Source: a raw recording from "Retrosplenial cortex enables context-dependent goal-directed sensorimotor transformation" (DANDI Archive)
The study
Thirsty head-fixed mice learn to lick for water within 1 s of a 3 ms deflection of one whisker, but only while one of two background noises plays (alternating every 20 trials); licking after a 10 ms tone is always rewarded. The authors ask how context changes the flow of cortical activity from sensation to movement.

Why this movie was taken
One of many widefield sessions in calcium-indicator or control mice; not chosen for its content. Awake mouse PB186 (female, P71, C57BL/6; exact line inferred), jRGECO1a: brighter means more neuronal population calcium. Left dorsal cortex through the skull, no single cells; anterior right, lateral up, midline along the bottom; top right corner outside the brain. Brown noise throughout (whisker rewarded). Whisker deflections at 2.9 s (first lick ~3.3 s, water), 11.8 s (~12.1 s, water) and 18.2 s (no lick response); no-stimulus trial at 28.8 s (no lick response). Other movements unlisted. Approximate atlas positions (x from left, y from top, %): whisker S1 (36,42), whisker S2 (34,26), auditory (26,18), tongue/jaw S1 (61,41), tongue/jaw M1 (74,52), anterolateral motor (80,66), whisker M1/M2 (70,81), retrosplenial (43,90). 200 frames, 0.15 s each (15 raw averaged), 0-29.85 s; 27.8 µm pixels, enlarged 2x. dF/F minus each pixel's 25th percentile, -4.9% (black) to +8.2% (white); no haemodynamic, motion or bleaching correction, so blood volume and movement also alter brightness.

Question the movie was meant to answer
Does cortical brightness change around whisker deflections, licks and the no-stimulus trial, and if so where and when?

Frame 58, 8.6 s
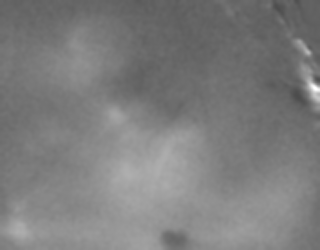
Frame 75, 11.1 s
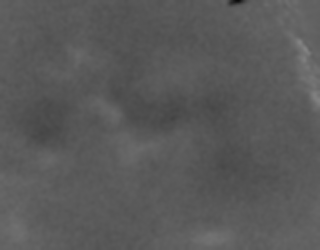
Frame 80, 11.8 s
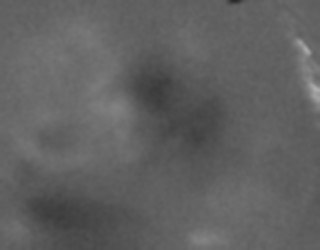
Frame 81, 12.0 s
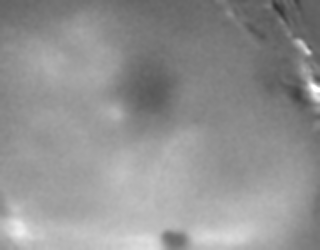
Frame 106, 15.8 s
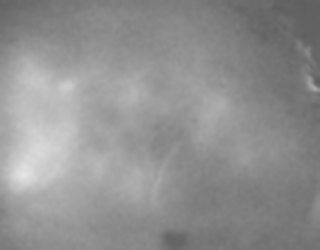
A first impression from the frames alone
The deflection-responsive whisker S1 spot lights up alone or at the start of untouched medial surges. Seen: a compact spot recurs at nearly the same place after deflections (3.0-3.1, 12.0 s), in the surges without listed touch (8.6, 25.8 s; also 10.7 s in the notes), and at 6.8 s with no medial surge. Established: free whisking should engage many whisker columns. A single focus is therefore unexpected unless one whisker dominates. Inference: if the stimulated whisker carries a particle or is the main intact whisker, body movement or whisking could load that follicle selectively. Otherwise training may have made that column unusually excitable, or it may be reactivated internally. The background does not describe how the whisker is deflected. The surge-locked cases and the isolated 6.8 s case may have different causes.

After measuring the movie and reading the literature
One whisker's brain patch lights without a flick
In one mouse left with a single long whisker that carried a metal particle, the small brain patch that answers a flick of that whisker also lit up six times in 30 seconds without a listed flick, three times clearly as the animal moved, so shaking of that whisker by the animal's own movement is the simplest but untested cause.

Two tests that would settle the cause could not be run: comparison with whisker video, and with untrimmed or untrained mice. What follows is seen in one mouse, PB186, in two 30 s excerpts.

Seen. The patch of cortex that answers the flicked whisker, about 0.4-0.5 mm wide, peaks nine times: after all three flicks and six times without one. Unlisted peaks at 6.75, 8.7, 10.8 and 25.95 s lie within about two pixels of the flick site, with similar size, and exceed their surroundings in unfiltered brightness. Two more are weak. The first reader's observation is therefore correct. Brightness gain does not explain it, and the single calcium-insensitive control movie shows none at 8 movement onsets.

Movement. Flicker outside the brain, a crude sign of movement, correlates with the patch outside flick periods in both sessions of this mouse (r 0.48 and 0.49). Three of six unlisted peaks in the main movie and two of two in the other session come with strong motion. But half of the main movie's movement onsets (4 of 8), and four of five in the other session, lack the spot; 28-41% of main-movie frames lie near motion by chance; and without the flicks the correlation map peaks elsewhere, at (114,160). At 6.75 s there is no visible motion. PB187 and PB177 do not establish the link.

Uniqueness is limited. Counting unlisted bouts alone, the site leads at one threshold (six against at most four), but at others different sites equal or exceed it. Ongoing activity visiting many foci is a real rival.

Explanation. The reader expected free whisking to engage many columns. In this experiment all whiskers except C2 were trimmed, and C2 carried the metal particle used to flick it. That meets the condition the reader proposed, and makes selective excitation of the C2 column by the animal's own movement the simplest account of the movement-linked cases (about 60%). It is inferred: particle load, the spared shaft, touch and central drive are not separated, and trimmed whiskers still move their follicles.

Known. C2-column neurons change activity when C2-only mice start whisking without touch (PMC10263341), and PMC10860602 discusses sensory reafference there. Spontaneous maps resembling C2-evoked ones are known (PMC7026117). The passages read of the source paper give the preparation, not this event. What remains is a wide-field example from one mouse: ordinary in kind, useful mainly as a caution that the flick site can be active in periods without a stimulus.

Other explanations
1. Central (motor, thalamic, arousal) drive at movement, possibly stronger in a column altered by training or trimming of neighbours: about 20%. For: POm follows whisking even after facial paralysis (PMC8660016, abstract only). Against: not specific to one column unless that column is more excitable. Not testable here.
2. Ordinary ongoing cortical activity that visits many S1 foci, this being one: about 15%. For: other sites recur as often at several thresholds; spot quiet in half the movement onsets; 6.75, 14.4 and perhaps 29.55 s fit it. Against: tight match of position with the deflection site and correlation with motion.
3. Unlisted touch or stray coil pulse: about 4%. No record of either.
4. Optical feature, motion or gain artefact: about 1-3%. Against: raw core exceeds ring, weak relation to global brightness, no event in the tdTomato movie. Only one control movie of one mouse.
For the single 6.75 s case, internal reactivation or ongoing activity together are about 50%; its local map resembles the evoked one (r=0.77), the S2 part does not (r=-0.41).

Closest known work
Nearest opened: PMC10263341 (passages): C2-only mice, C2-column neurons, onset of free whisking without touch; excitatory, PV and VIP neurons depolarise, PV firing +10.6 Hz, excitatory 0.2 Hz. Same column, trimming and no-touch condition; differs in single-cell recording in C2 only, no particle, no map. What is left as new here is only a wide-field view of brightening at the C2 site near movement, in one mouse.
PMC10860602 (opened, passages): C2-only mice, whisking-related activity in the C2 column; names sensory reafference as likely driver of whisking-phase tuning. No map in passages read.
PMC7026117 (opened, passages): spontaneous dye-imaged motifs matched to C2-evoked templates; same idea of spontaneous events like evoked ones, no movement link in passages read.
PMC13313688 (opened, passages): same recordings, evoked averages.
PMC8285666 (opened, passages): C2-only detection task, wide-field, stimulus-aligned.
PMC8660016 (abstract in search only): whisking-related POm activity survives facial paralysis.
Ferezou et al. 2006 (not opened; citation seen): voltage-dye imaging of whisker touch in freely moving mice; a lead only.

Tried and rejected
Projection, averaging, excerpting: frames average 15 raw frames and are smoothed 0.8 px; this blurs timing but cannot place a new focus repeatedly on the deflection site. Per-pixel percentile subtraction is a fixed offset. High-pass ringing beside dark patches was checked with raw core versus ring: 4 of 6 unlisted peaks clear, 14.4 s marginal, 29.55 s inside recovery from a dark trough. The 30 s excerpt limits counts; it was not chosen for this event.
Dropped after checks: 'most repeatedly active site' as a general claim (threshold-dependent); 'movement map peaks at the spot' (fails without deflections); any claim for a second mouse; 'spot starts every medial surge' (absent at 6.45 and 25.2 s, and in the sister session's 11.4-11.55 s tone/lick surge); S2 co-activation as a signature (r from -0.41 to 0.61).
Rejected: brightness gain; fixed feature shared with the control movie.

